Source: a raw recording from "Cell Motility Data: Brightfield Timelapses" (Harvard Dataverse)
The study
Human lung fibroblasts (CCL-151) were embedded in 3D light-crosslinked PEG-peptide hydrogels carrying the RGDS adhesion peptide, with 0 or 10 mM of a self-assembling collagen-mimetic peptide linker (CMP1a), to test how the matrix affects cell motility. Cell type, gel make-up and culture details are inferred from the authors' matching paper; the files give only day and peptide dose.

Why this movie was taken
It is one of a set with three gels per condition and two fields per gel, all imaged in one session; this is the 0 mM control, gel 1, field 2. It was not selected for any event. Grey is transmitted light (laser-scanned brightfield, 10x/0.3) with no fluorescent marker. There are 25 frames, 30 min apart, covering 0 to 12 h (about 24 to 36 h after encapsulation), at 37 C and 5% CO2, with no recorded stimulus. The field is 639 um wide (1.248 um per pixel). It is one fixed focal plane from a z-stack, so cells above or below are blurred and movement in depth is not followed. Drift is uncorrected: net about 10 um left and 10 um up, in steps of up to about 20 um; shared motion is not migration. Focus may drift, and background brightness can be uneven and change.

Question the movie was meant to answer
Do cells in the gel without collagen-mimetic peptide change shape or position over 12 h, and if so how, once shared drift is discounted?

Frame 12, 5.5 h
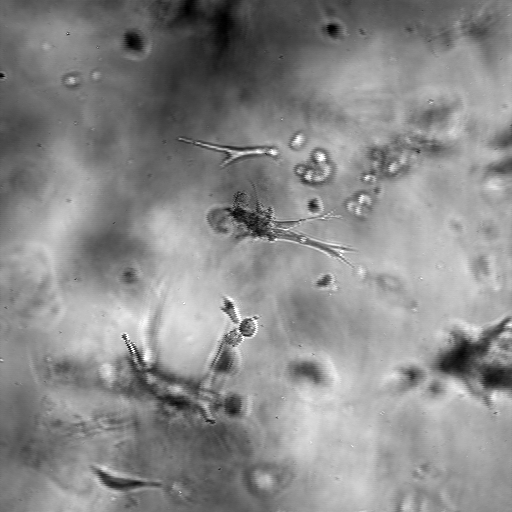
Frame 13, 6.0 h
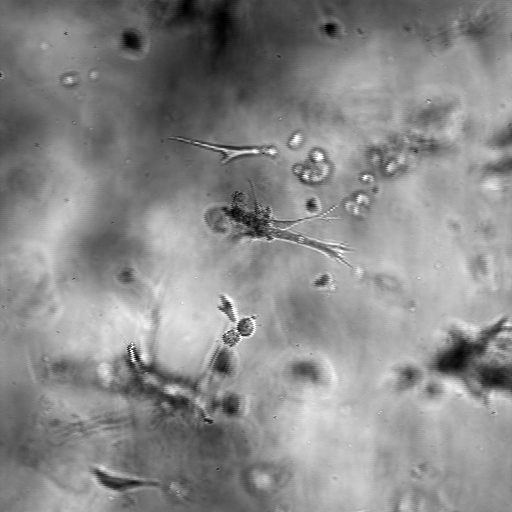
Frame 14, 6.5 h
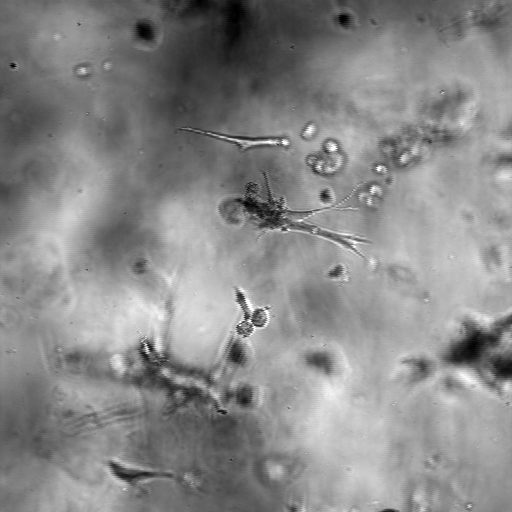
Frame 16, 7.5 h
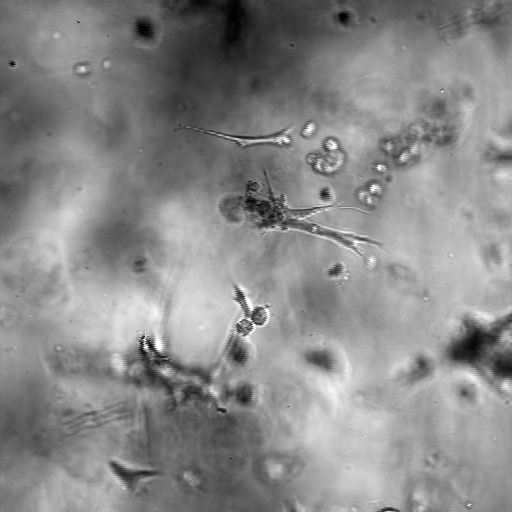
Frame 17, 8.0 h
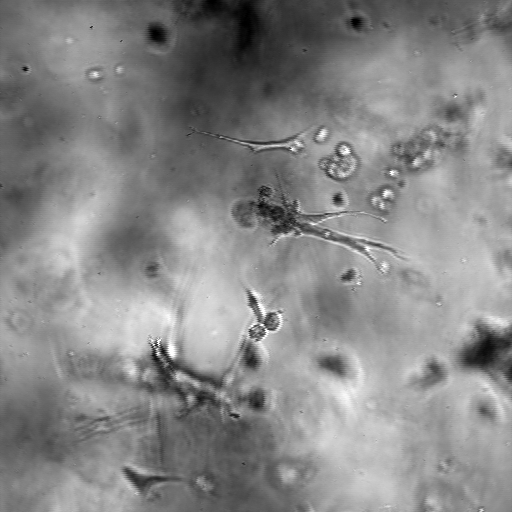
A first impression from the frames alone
An out-of-focus body advances in alternating long and short steps along a path that bends. Seen: measured by eye against the small stationary lobed body nearby, half-hour steps from 6.5 to 10.5 h are roughly 15, 8, 18, 12, 24, 8, 29 and 6 um, so long and short steps alternate. The path first runs obliquely beside the dark mass's lower edge, then turns toward the lower edge of the field, so my earlier 'straight line' was too simple. The outline also changes between smeared or stretched and round. Known: cells in 3D often move in bursts, by protrusion followed by contraction and rear release. Inference: this could be a cell with a stepping cycle near 1 h, perhaps first guided by its neighbour's edge. A sinking loose body would more likely move smoothly, though gel obstacles could also give steps. With 30 min sampling, a 1 h alternation sits at the limit of detection and may be chance.

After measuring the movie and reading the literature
A blurred cell advances in uneven steps
One out-of-focus body, probably a fibroblast leaving a dark cell mass, travels about 180 µm in half-hour steps that alternate long and short for 4.5 hours, tending to reach forward before long steps, which fits ordinary reach-then-pull migration but does not establish a regular rhythm.

What could not be tested comes first. There is no z-stack, nuclear dye or faster sampling, so cell identity, depth motion and a true 1 h cycle remain untested. The replication that could be run failed: 0 of 3 blurred bodies tracked in two other movies (both 10 mM) alternate persistently. No body was tracked in the three other 0 mM movies.

The one body itself is real and moves on its own. At frame 11 a dark spur grows from the dark cell mass, and by frame 12 a round body stands free there. It runs beside the mass, bends downward and reaches the lower edge by frame 25, covering about 180 µm relative to a still neighbour.

Half-hour steps from frame 14 to 23 are 16.4, 6.6, 18.1, 12.7, 24.3, 8.4, 29.3, 6.9 and 20.3 µm, close to the first reader's estimates. Six centring methods and two drift references agree. The next step, 18.3 µm, blurs the rhythm. Shuffling all 12 uncut steps gives p = 0.014-0.13 depending on the statistic, on a feature chosen after it was noticed. Other moving regions do not share the rhythm throughout, although the dark-mass edge does for the last three intervals. A regular cycle is at most suggested.

Shape adds moderate evidence. Late in the track a front reach of about 24-27 µm precedes steps of 18-29 µm, and 16-18 µm precedes 7-8 µm. Over 12 frames reach correlates with the next step (Spearman 0.57-0.86), and still does when measured along the past heading, while rear extent does not. Against it: after removing the time trend 6 of 18 settings are not significant along the next heading (all 18 remain so along the past heading), the largest reaches are capped by the search window, and frames 14-16 do not fit.

Could the raw-data handling produce this? Single-plane imaging hides depth motion and defocus can distort outlines, so apparent steps or stretching could partly reflect depth; ring size shows no alternation, a weak check. Half-hour sampling could turn irregular bursts into apparent alternation. No averaging or projection is involved.

I commit to an out-of-focus fibroblast using ordinary extend-then-translocate migration (about 70%), with alternation more likely chance plus coarse sampling than an oscillator. The gait is known in human dermal fibroblasts in PEG-RGD gels (PMC3857815); stick-slip and oscillating-rear gaits are known on fibres and lines. Only the unreplicated rhythm would be new. The dataset record does not mention it; the source paper could not be read.

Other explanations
1) Irregular bursts alternating by chance: most likely for the RHYTHM (about 65%). Permutation p 0.005-0.13 depending on statistic and window, chosen after looking, 0 of 3 comparators. 2) Regular ~1 h protrusion-contraction cycle: about 15% for the rhythm; the needed test, 2-5 min imaging, cannot be run here. 3) Drift, centring noise or uneven frame intervals: about 5%. Two drift references and six centring methods agree. Interval check: no region shares the body's parity over the whole run; the dark-mass edge does share it for the last three intervals (20->23), while the upper thin cell runs opposite over 18->22. Coarse, so unequal timing is unlikely but not excluded. 4) Passive sinking or flow of a loose body: about 10%. Against: forward reach and a curved path beside still neighbours. Not excluded without z or a nuclear marker. 5) Alternation between sideways and depth motion: about 10%. Ring radius stays about 19-25 µm except frame 18 (33-34 µm), without alternation, but that is a weak depth proxy. 6) Guidance by the neighbour's edge: untested. 7) Several objects crossing the plane: unlikely, one body is seen in each frame.

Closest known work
Nearest: PMC3857815 (opened): primary human dermal fibroblasts in 3D PEG gels with CRGDS show 'elongation, attachment, cell body translocation, and rear release' (text, Fig. 3A caption, Movie S2, 10 min/frame). Same: human fibroblast, PEG-RGD gel, extend-then-translocate. Differs: dermal, no ~1 h alternation in the passages read. Left as new: only a possible regular ~1 h alternation in one blurred lung-fibroblast-gel body, unreplicated. PMC9982589 (opened): cells on 1D fibres use a stick-slip mode, the leading edge growing and the rear retracting in slingshot manner. PMC11062138 (opened): review of 1D migration, with a moving oscillatory state (rear oscillates, front nearly steady) and stop-and-go dendritic cells. PMC6863396 (opened): protrusion and rear-retraction cycle in 3D matrix. PMC13306593 (opened): related peptide gels with tumour cells. PMC6941913 (stick-slip on lines): not in the open collection, not read.

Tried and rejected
Centring noise as source (rejected). Drift reference as source (rejected). Alternating acquisition interval (unlikely: no shared parity over the whole run, though the dark-mass edge matches for three intervals). Rear extent as predictor (n.s.). Aspect ratio as readout (no clear alternation). Defocus alternation (not seen with a weak proxy). Replication of alternation (failed, 0 of 3 bodies).

